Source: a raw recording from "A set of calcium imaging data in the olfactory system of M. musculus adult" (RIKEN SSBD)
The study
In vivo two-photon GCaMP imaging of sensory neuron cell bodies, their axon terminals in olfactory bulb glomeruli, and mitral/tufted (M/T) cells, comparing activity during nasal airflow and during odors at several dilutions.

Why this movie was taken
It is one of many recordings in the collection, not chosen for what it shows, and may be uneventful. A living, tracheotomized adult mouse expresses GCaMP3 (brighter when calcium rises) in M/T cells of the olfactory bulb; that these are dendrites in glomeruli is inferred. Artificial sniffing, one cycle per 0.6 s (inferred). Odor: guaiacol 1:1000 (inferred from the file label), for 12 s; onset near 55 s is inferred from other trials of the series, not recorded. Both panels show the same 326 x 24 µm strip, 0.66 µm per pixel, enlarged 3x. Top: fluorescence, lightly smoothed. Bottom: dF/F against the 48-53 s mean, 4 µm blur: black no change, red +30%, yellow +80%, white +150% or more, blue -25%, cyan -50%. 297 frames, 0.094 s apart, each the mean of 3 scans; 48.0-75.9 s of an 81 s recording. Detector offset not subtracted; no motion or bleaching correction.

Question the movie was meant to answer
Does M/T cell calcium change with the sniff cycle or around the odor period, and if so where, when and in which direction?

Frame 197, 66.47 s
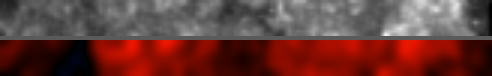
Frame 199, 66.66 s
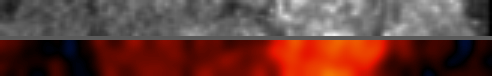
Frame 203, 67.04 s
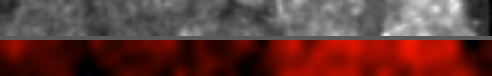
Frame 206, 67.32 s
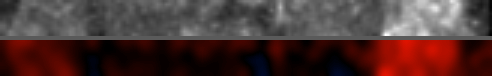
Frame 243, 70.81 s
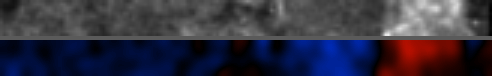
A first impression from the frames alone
A single thin process has a slow after-response that peaks about 1 s after odor ends. Seen: the narrow process is visible before odor, then brightens at 67.89, 68.64 and 69.49 s while the neuropil beside it is below baseline. The notes put its peak near 20% at 68.45 s and its end near 70.3 s. One transient lasting 2-3 s is unlike the pulsed neuropil. Inference: an M/T dendrite belonging to another glomerulus, a cell with an odor-off response, or a structure displaced by a vessel in the dark gap.

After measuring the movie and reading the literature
One thin nerve fiber lights when odor stops
In a mouse's smell center, one thin nerve fiber at the edge of an odor-activated cluster roughly doubled its brightness for about two seconds after the odor ended, in all four repeats examined, while the cluster beside it fell quiet.

The deciding tests, varying odor duration and tracing the fiber in depth, cannot be run here; cell type and cause stay inferred.

What is seen: when guaiacol ends, the strongly driven glomerulus stops pulsing and settles 14-20% below its pre-odor level. A thin fiber at its left border does the opposite. It brightens within about half a second, stays near maximum from 1.1 to 2.0 s after the odor's end, and fades with a time constant near 0.9 s. It does so in 4 of 4 trials, by +93 to +120%. The first reader's 20% came from a blurred map.

Movement is unlikely: the fiber's position is fixed and texture elsewhere does not dip. But the frames are enlarged from pixels of about 2 um, so constant width proves little. A few small bright spots also change somewhat, without the fiber's time course. Averaging and smoothing could not create such a repeated local event.

The process seen before odor is really two overlapping ones: a bent dendrite that lights with the driven glomerulus, and a straight fiber running down-left. Unmixing with another trial's maps suggests the second is silent early in the odor and reaches about a fifth of its peak late in it, 4 of 4 trials; simple ridge contrast does not show this in the lower part. Sniff rhythm on the plateau is within noise in 3 of 4 trials and just above in the fourth, always below the far-right glomerulus. 

Two results narrow the claim. Half-rise is as tightly locked to onset (12.43-12.53 s) as to the end (0.47-0.57 s), so a very delayed onset response is formally open. And a second, 4-pixel spot in the far-right glomerulus is also strongest after odor.

Best reading: an off response in a single mitral or deep tufted dendrite. The nearest opened paper, PMC4219419, reports occasional off responses in mitral cells and none in nearly 1000 external tufted cell-odor pairs. Off juxtaglomerular cells exist too. Release from inhibition has been proposed for glomerular off responses, but no clear suppression was measured here. 

Off activity in these cells is known. What remains new is small: one resolved off fiber beside an on glomerulus, in one animal, for one odor. The source paper could not be opened and may plot it.

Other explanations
1) Movement or focus shift (about 4%): against - position, texture, landmarks, 4/4 repeats. For - strip shifts by up to about 1 displayed px (0.7 um) between pre-odor and after-odor; width is resolution-limited; small landmarks C and E also change brightness somewhat (C 75 -> 102-105 in trial 1), though they are raised before the fiber peaks and do not follow it. 2) Same dendrite merely unmasked when neuropil dims (about 2%): against - absolute brightness doubles and shape differs. 3) Dendrite sharing the rebound of the far-right (or left) glomerulus (about 15%): for - far-right rebounds at odor end and holds a 4-pixel off-stronger spot; against - it pulses, outlasts the fiber (about +40% at 2.5-4 s) and begins about 70 um away. 4) Juxtaglomerular, external or superficial tufted process (about 25%): off-responding juxtaglomerular cells exist (PMC3578271). 5) Off-rebound of sensory input, or odor clearing: could drive the fiber; not testable. 6) Very delayed response to onset (about 5%): equally time-locked here, but would need a 12.4 s delay coinciding with odor end.

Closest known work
Nearest opened: PMC4219419 (passages read): same - mitral cells occasionally show off-responses; differs - classified by cell, no off dendrite beside an on glomerulus in the passages read. PMC13066794 (passages read): nearly exclusive ON and OFF groups of M/T dendrites, release of inhibition proposed; differs - pooled per glomerulus, awake. PMC3578271 (passages read): off juxtaglomerular cells, 3% of responders, latency follows odor duration; differs - other cell classes, somata. PMC6397952 (passages read): M/T units selective for concentration decreases; spikes. PMC3610170 (passages read): sniff bursts can mimic offset responses when awake; here sniffing is artificial (inferred). PMC5890244 (nothing on odor end): sister cells are temporally diverse. PMC8059884: glutamate input to M/T dendrites is diverse in time. Patterson et al. 2013 on odor afterimages: recalled, not found or opened. Left as new: one resolved off fiber at the edge of an on glomerulus, with its time course.

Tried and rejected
Could processing have made it? The movie is a 3-scan mean, smoothed and enlarged 3x; these blur a fiber but cannot add a 2 s event at one place in 4/4 trials, and it survives at native sampling. It is excerpted before 81 s, which leaves the event whole. Saturation: 0.6% of core pixels. Circular unmixing in a check (maps from the same trial): repeated with maps from another trial, same result. Motion, landmarks and unmasking: as under rivals. 'Only off structure in the strip': withdrawn, a second 4-pixel spot passes. Timing as proof of off rather than on: withdrawn.

